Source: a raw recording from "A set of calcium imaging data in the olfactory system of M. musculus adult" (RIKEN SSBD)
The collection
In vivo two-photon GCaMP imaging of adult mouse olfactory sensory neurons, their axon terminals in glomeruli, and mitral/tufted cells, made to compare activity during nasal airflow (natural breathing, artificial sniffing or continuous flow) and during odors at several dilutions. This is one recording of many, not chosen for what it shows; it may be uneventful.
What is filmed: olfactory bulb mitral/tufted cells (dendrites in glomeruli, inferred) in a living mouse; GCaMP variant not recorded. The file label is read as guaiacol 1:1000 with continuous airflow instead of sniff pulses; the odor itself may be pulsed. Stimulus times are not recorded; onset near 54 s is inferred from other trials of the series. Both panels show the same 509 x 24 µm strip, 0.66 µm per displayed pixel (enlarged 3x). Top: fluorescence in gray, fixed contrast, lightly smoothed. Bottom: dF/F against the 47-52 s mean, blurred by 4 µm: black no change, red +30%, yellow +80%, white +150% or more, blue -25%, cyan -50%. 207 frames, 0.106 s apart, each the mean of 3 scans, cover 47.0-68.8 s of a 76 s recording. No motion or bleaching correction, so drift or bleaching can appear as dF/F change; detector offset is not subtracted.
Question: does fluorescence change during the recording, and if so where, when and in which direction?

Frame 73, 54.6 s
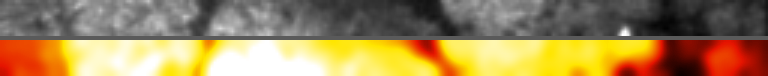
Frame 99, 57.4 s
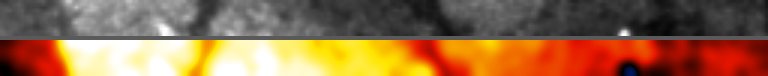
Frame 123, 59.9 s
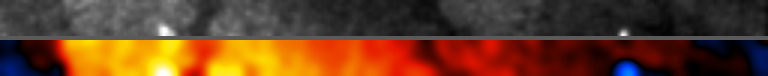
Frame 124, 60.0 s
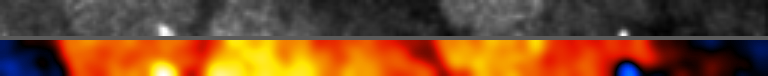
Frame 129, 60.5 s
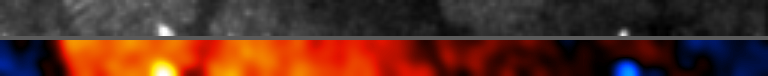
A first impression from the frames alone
One patch answers only the first pulse strongly, next to a neighbour that keeps responding. Seen: the far-end tufts reach about 130% at 54.8 s, collapse to about 20% by 55.25 s, and reach only 10-25% in later bouts, while the adjacent patch still exceeds 150% at crests. The border is sharp. Inference: rapid receptor adaptation, depletion at sensory terminals, presynaptic inhibition, or lateral inhibition from the slightly earlier strong neighbour could turn this glomerulus into an onset detector. Some first-bout light could be scatter from the neighbour, but the sharp border argues against that as the whole cause.

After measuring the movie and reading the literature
One smell-bulb patch answers mainly the first pulse
In a live mouse, one patch of smell-processing nerve endings lights up strongly at the first odor pulse and only weakly at the next nine, while the patch beside it keeps responding, and this was seen in 6 of 6 recordings that appear to show the same strip.

No test here can assign a cause: there is no imaging of sensory terminals, no dose series, no drug and no stimulus trace. What can be settled is the response itself, and it is real.

The patch at the left end of the strip responds to ten odor pulses, 0.6 s apart, almost only at the first. It rises to +130% at 54.83 s, falls to +20% by 55.25 s, then peaks at +31% sinking to +11%. Its neighbour gives about +229% at the first pulse, +223% at the second and +175% at the tenth, once the saturated colour display is replaced by the gray panel. In 6 of 6 movies the patch's second-to-first ratio is 0.16-0.34, against 0.93-1.07 next door. These movies appear to repeat one strip in one animal. A scan along the main strip finds no other place below 0.45, but the right end is a milder onset responder and a strong one with acetophenone in two movies.

Processing could not have produced it. Averaging three scans and blurring by 4 um smooth the traces but cannot make one patch fall while its neighbour stays up; the 47-52 s baseline is the same for all pulses, and the excerpt contains the whole train. Scatter would supply +13% at the far edge, where +125% is measured, though it does add to the late responses near the border. Lateral drift, under 2 um, is too slow.

The fall follows about the signal's own decay rate, which suggests that drive to the patch nearly stops. I favour fast loss of sensory input by adaptation or depression (50%), with a large share of bulbar inhibition quite possible (40%). One result counts against plain adaptation: with acetophenone, peaks at pulses 3-6 exceed that at pulse 2 in 3 of 3 movies. I first read this as an odor difference, because guaiacol peaks decline steadily. A further test weakened it: measured from the trough, guaiacol shows a second-pulse dip as well, partly because the tail of the first response lies under it, and by window mean the rebound is small in two acetophenone movies and about absent in the third. The adjacent patch leads in only 3 of 6 movies, by less than one frame, so it is not supported as the suppressor.

The nearest paper opened is Moran et al. (PMC8059884). It reports glomeruli with input that is transient at odor onset beside others that persist, odor dependence, strong adaptation at higher dose with 2-Hz inhalation, and matching output-cell calcium. This patch is one more case. Only the possible second-pulse dip is left as new. The source paper was not available and may show this patch.

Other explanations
1. Lateral or feedforward inhibition. For: C, D and E reach half-rise before A in 3 of 3 guaiacol movies, E in 6 of 6; pulse-2 dip with partial recovery in 3 of 3 acetophenone movies. Against: B is not a consistent leader (before A in 3 of 6, equal in 1, after A in 2), although those differences, 23-62 ms, are below the 106 ms frame interval and come from interpolation; Moran et al. found suppressive M/T calcium signals nearly always with reduced glutamate. About 25%.
2. GABA-B presynaptic inhibition. For: its block raised second-inhalation glutamate, in the excerpt more than the first. Against: those changes are about 1.15- to 1.48-fold, whereas A loses 66-84% at pulse 2. About 15%.
3. Scatter from B: rejected for the first peak, contributes to late signal.
4. Motion, focus, bleaching: under 3%. Pre-to-post shift up to 2.35 px, far slower than the collapse; axial shift was not measurable, but 6 of 6 repeats locked to pulse 1 argue against it. Registration during odor failed.
5. Larger first dose: other patches give pulse 2 about equal to pulse 1 (C-F 0.90-1.07 in 6 of 6 movies). A small overshoot seen only by an insensitive patch is not excluded.
6. Saturation: display saturation removed; indicator saturation could hide some adaptation in B, but lower-amplitude D, E and F also stay at 0.90-1.07 at pulse 2.

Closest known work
PMC8059884 (Moran et al. 2021, opened), nearest: glutamate input to mitral/tufted tufts shows 'transient increases that occurred immediately after odorant onset' beside persistent inhalation-linked ones, varying between glomeruli and odors; highly adapting at higher dose with 2-Hz inhalation; M/T calcium matches. Same phenomenon and similar rate; differs in sensor, odors and airflow. The passages read do not describe a second-pulse dip with partial recovery.
PMC8578712 (passages): receptor blockers modestly change adaptation across inhalations.
PMC8474650 (passages): heterogeneous adaptation of M/T glomeruli over separate odor presentations.
PMC4585128 (passages): habituation after 30 s odor is peripheral; cites Lecoq 2009 for fast peripheral adaptation.
PMC11908152 (passages): some M/T glomeruli respond less at higher dose, stated not to be rapid adaptation.
PMC3610170 (passages): models sniff response amplitude by sniff number, with habituation.
PMC6597857 (passages): single-inhalation dynamics.
PMC6666444 (Lecoq et al. 2009): not in the open collection.
Left as new: only the possible second-pulse dip, which is weakly supported.

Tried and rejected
Scatter as the source of the first peak (0.13 predicted, 1.25 measured); display saturation; lateral drift as the cause; a larger first dose for all patches; B as a consistently earlier suppressor (3 of 6, below frame interval); a clean odor contrast of rebound versus steady decline (depends on peak, trough or mean measure); uniqueness of A (G also adapts). Registration during odor failed. A final literature search for second-pulse dips could not run (limit reached).

